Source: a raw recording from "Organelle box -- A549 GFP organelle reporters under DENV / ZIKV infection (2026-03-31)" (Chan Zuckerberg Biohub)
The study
Live A549 human lung adenocarcinoma cells, each well carrying one GFP-tagged organelle marker, are imaged in 3D every 6 h on a spinning-disk confocal, in Dengue-infected, Zika-infected and two uninfected control wells.

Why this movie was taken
It is one of 9 Dengue fields (well C6) with this marker, in a collection that lets organelles be compared between conditions; it was not chosen for what it shows. Left panel: GFP-RAB11A, a marker for recycling endosomes, as a maximum projection that may not span the full cell depth, shown with gamma 0.7 and fixed contrast; the brightest parts can saturate. Right panel: label-free phase of the same field, one plane. There are only 4 frames, at 0, 6, 12 and 18 h after the first; filming began a few hours after virus was added, dose not given. Scale 0.352 µm per pixel (each panel about 210 µm wide at the file's full size). No channel reports which cells are infected. Cells can move, divide or detach unseen between frames. Bleaching, drift and focus are not corrected. Fields of one well may overlap and are not independent replicates.

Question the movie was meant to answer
In a Dengue-exposed well, do the RAB11A signal, its distribution in the cells, or the cells themselves change over 18 h, and if so how?

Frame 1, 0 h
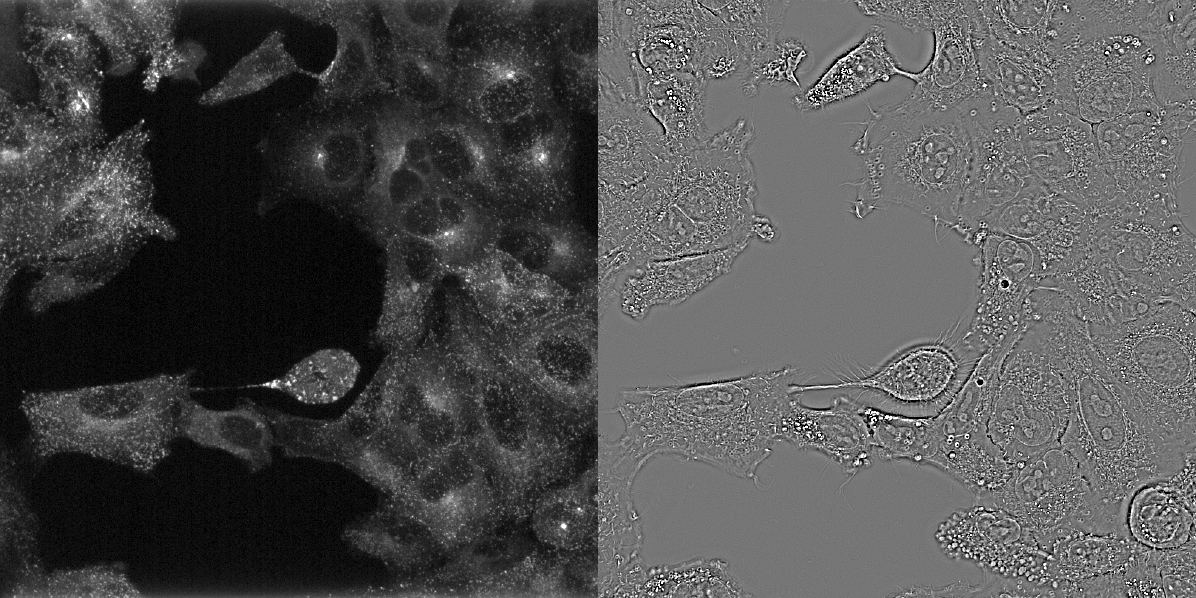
These A549 cells, a lung epithelial line, are sorting endocytosed cargo back to their surface, and GFP-RAB11A marks the compartment that does it. GTP-bound RAB11A sits on recycling endosomes and recruits effectors that couple them to motors, returning receptors and integrins to the plasma membrane; inactive RAB11A is held in the cytosol. In many cell types these endosomes cluster around the centrosome and send carriers outward along microtubules.

Both arrangements are present here. Several cells in the crowded sheet have one compact bright focus beside the nucleus, probably the pericentrosomal compartment, while spread cells bordering the gaps carry many scattered puncta, dense at some corners and protrusions. Diffuse signal around dark nuclei probably includes cytosolic RAB11A and unresolved vesicles. Brightness varies between cells, perhaps through expression or thickness.

Dengue enters by endocytosis, replicates on ER membranes and leaves by secretion, so infection could disturb this traffic. Only hours after virus addition, most cells are flat and attached. One teardrop-shaped cell, with a thin tail, fine retraction fibres and bright puncta at the tail's base, is probably retracting or migrating; a rounded cell in the sheet could be dividing or detaching. Neither identifies infection, so this frame is the baseline, though not a pre-infection one.

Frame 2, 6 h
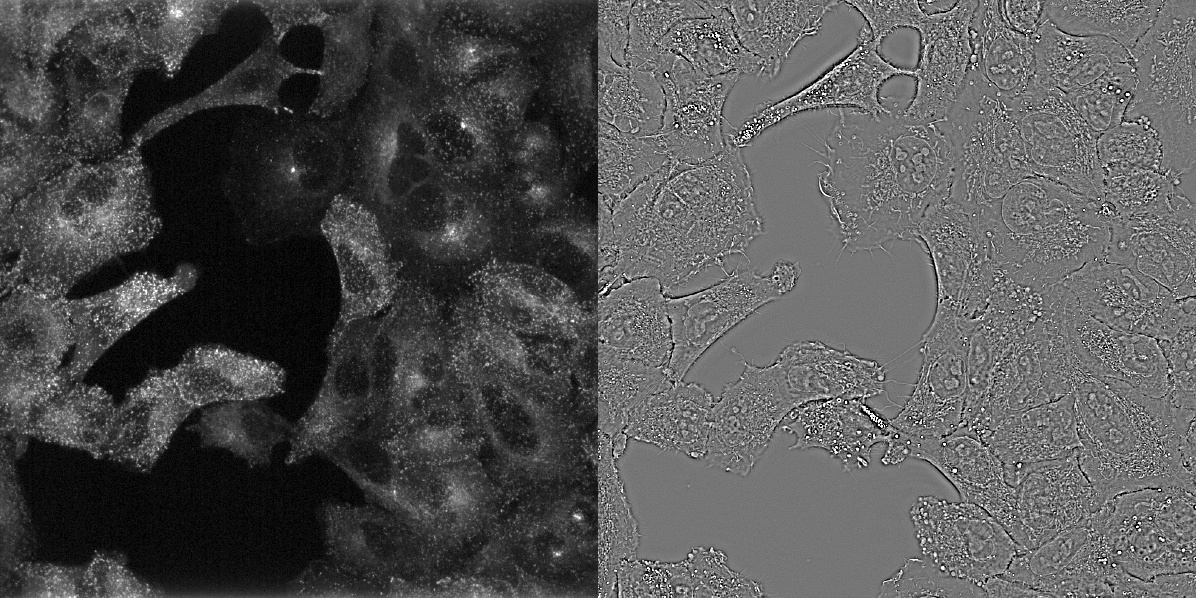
The A549 cells are migrating and spreading into the open space, which falls from about 29% to 19% of the field. On the left, two groups that were separated at 0 h now meet, and a cell above the gap has stretched from about 44 to 65 µm into a long bridge. The teardrop cell is no longer recognisable; it may have respread or moved off, but 6 h is too long to trace it.

Two cells reaching into the gap carry dense RAB11A puncta between nucleus and gap-facing end, although one ends in a rounded, granular tip with few puncta, perhaps a bleb or a retracting edge. RAB11 recycling can return integrins to the front of migrating cells, and depleting the RAB11 effector RCP slows A549 movement (PMC5739595), so this polarity could support movement; greater thickness would also brighten these regions. The spread cell opposite keeps its focus beside the nucleus while its surrounding signal drops by about a fifth. Thinning as it spreads is the likelier reason, because signal across all cells does not fall, which argues against bleaching.

The rounded cell in the sheet, which carried two RAB11A foci about 8 µm apart, has given way to flat cells with foci about 15 µm apart. Two foci would fit separated centrosomes in a dividing cell, so division is likely though unseen. Most cells remain attached, with no shared RAB11A shift pointing to infection.

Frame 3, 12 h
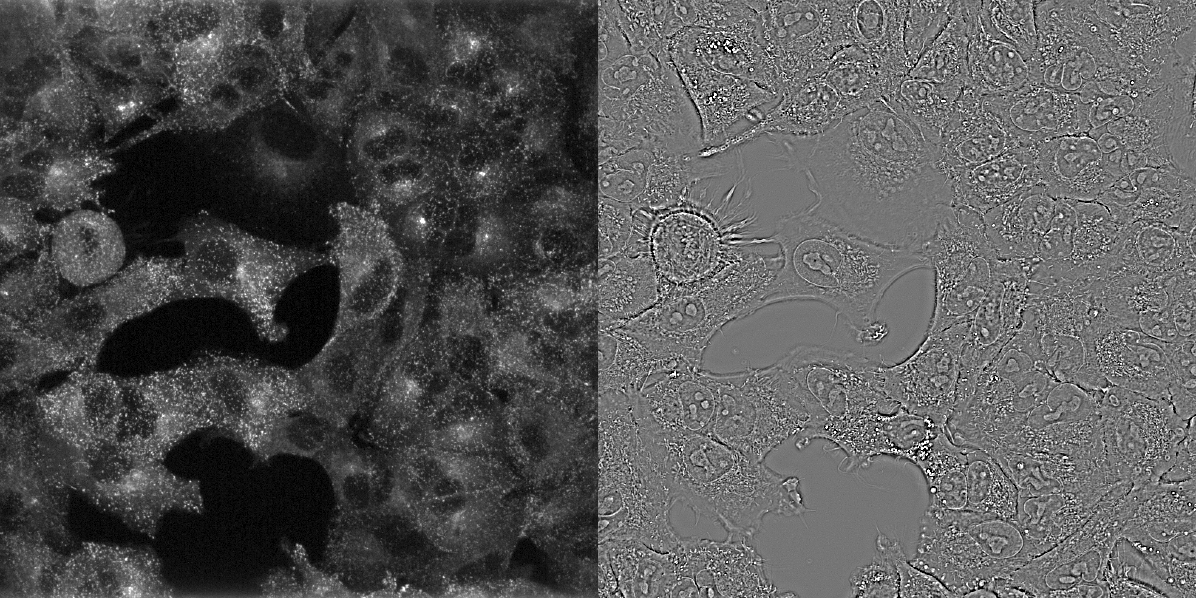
The A549 cells keep closing the open space, now about a tenth of the field. A cell from the left has crossed the central gap to the right-hand sheet, making a new bridge, while the strand of cells below it, which already joined the two sides, has thickened with puncta-rich cells. The thin cell above has spread over most of the upper opening as a flat sheet so poor in RAB11A that it looks like empty space in that channel, so little truly open ground remains there.

One cell has rounded up, still anchored by radiating retraction fibres. RAB11A puncta and diffuse signal fill it evenly around an irregular dark centre, which fits condensed chromosomes excluding the marker after nuclear envelope breakdown. Mitosis is therefore likelier than virus-induced detachment, though division is not seen. Recycling endosomes associate with centrosomes in other dividing cells (PMC8933627); no polar clusters are obvious here.

A granular tip with dense puncta behind it appears again, on the cell now spanning the gap. If it is the same structure, it has outlasted an ordinary bleb, and pointing sideways into the gap it weakens the idea of RAB11A supplying an advancing front. Uninfected A549 cells form similar tips, so it needs no viral cause. The thin cell has lost its sharp focus, but broader signal remains in the same place beside the nucleus, so loosening of the cluster or defocus fits better than loss of the compartment. Elsewhere juxtanuclear foci persist, so no shared infection-like shift appears.

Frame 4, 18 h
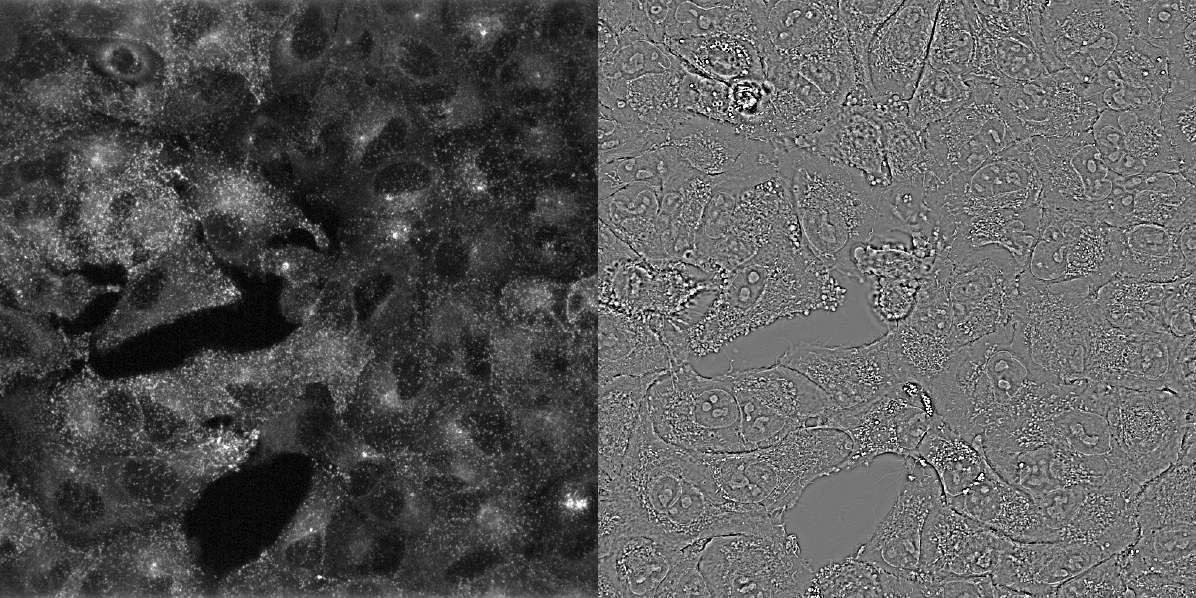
The A549 cells have closed the upper opening: flat cells packed with RAB11A puncta now occupy much of the space beside the former rounded cell, and two main gaps remain, about 3% of the field in all. The rounded cell is gone. Neighbouring flat cells could include its daughters, which would fit mitosis, but a contracted, granular cell held by retraction fibres now lies about 20 µm away and could be the same cell or another, so its fate stays open.

RAB11A puncta crowd the corner of a triangular cell at the gap and the tip of another below it, while a third cell carries them in a hooked process. The triangular cell's whole gap-facing edge is beaded with small blebs, which fits retraction or stress better than a spreading front. Across the gap from it, a contracted, blebbing cell still keeps a bright RAB11A focus. Elsewhere a small refractile body with little RAB11A, possibly a dying cell, sits against a compact cell whose RAB11A forms a ring around its nucleus. Near the edge of the sheet, one cell holds an unusually large, irregular juxtanuclear cluster of about 20 µm².

Juxtanuclear foci persist across the sheet beside scattered puncta, with no common RAB11A shift or widespread cell loss. Uninfected wells close their gaps to a similar extent over the same time and also contain a few refractile or blebbing cells, so neither change points to Dengue by itself.

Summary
A549 cells use RAB11A recycling endosomes to return internalised receptors and adhesion proteins to the plasma membrane. At 0 h, some cells gather this compartment into a focus beside the nucleus, while others, especially at the gaps, carry mostly scattered puncta. A rounded cell with two foci is replaced by flat cells with separate foci at 6 h, so it probably divided. By 6 h, cells have spread and moved into the open space, and two reaching into it are rich in puncta. By 12 h, one new bridge crosses the central gap, an existing strand below it has thickened, and a thin, RAB11A-poor cell covers most of the upper opening. One cell is rounded, with RAB11A spread through its cytoplasm around a dark centre, probably in mitosis; division itself is not seen. By 18 h, open space has fallen from about 29% to 3% of the field; a few cells are contracted or blebbing, and one small refractile body may be a dying cell. Migration and spreading probably account for most of the closure, and division may contribute. Both RAB11A arrangements persist throughout, so the recycling compartment stays organised while individual cells change shape.

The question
Partly. The cells clearly change: gaps nearly close and the layer stays largely attached. Four uninfected fields from two wells do the same (25–40% open falling to 1–5%) and also contain a few refractile or blebbing cells, so these changes are not specific to the Dengue well. RAB11A distribution changes in individual cells, such as the rounded cell at 12 h; the spread cell whose sharp focus is missing at 12 h may only be defocused. No shared shift appears, because juxtanuclear foci and scattered puncta occur in all four frames and in the controls. RAB11A signal per cell area rises by only about 6% here and 9% in a second Dengue field, while it falls by 1–13% in the four uninfected fields; puncta density follows the same pattern. That is at most a hint: it rests on one Dengue well, is smaller than the spread between fields, and could reflect crowding, thickness or focus. The movie cannot say whether Dengue causes or fails to cause any of this, since infected cells are unmarked, and a subtle effect, or one in few cells, remains possible.

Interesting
1. Cells on the left carry about 1.5 times as many detectable puncta per area as the crowded sheet on the right, and the difference remains at 18 h when the left is almost closed too. It shrinks when puncta are judged against local brightness, so marker expression or thickness probably explains much of it, rather than open space alone. Confidence is high for the pattern, low for its cause. Test: compare puncta per cell volume with expression level and local density in infected and control wells.

2. A granular, rounded tip with puncta behind it appears at 6 and 12 h, and a similar granular knob sits on a nearby cell at 0 h. Uninfected cells make such tips too, so they are probably ordinary retracting edges or long-lived protrusions. Confidence is low that it is one structure. Test: minute-scale imaging with membrane and actin markers.

3. At 18 h, one cell near the right edge has an irregular juxtanuclear RAB11A cluster of about 20 µm², the largest in this movie. A few uninfected cells reach a similar size, mostly as clusters at cell tips and once as a looser cluster in the cell body. It could be clustered endosomes, stress or marker overexpression; infection is only a guess. Confidence is high that the cluster exists, low for its cause. Test: stain for Dengue NS3 or double-stranded RNA, centrosomes and lysosomes, and count such clusters in every field of all wells.

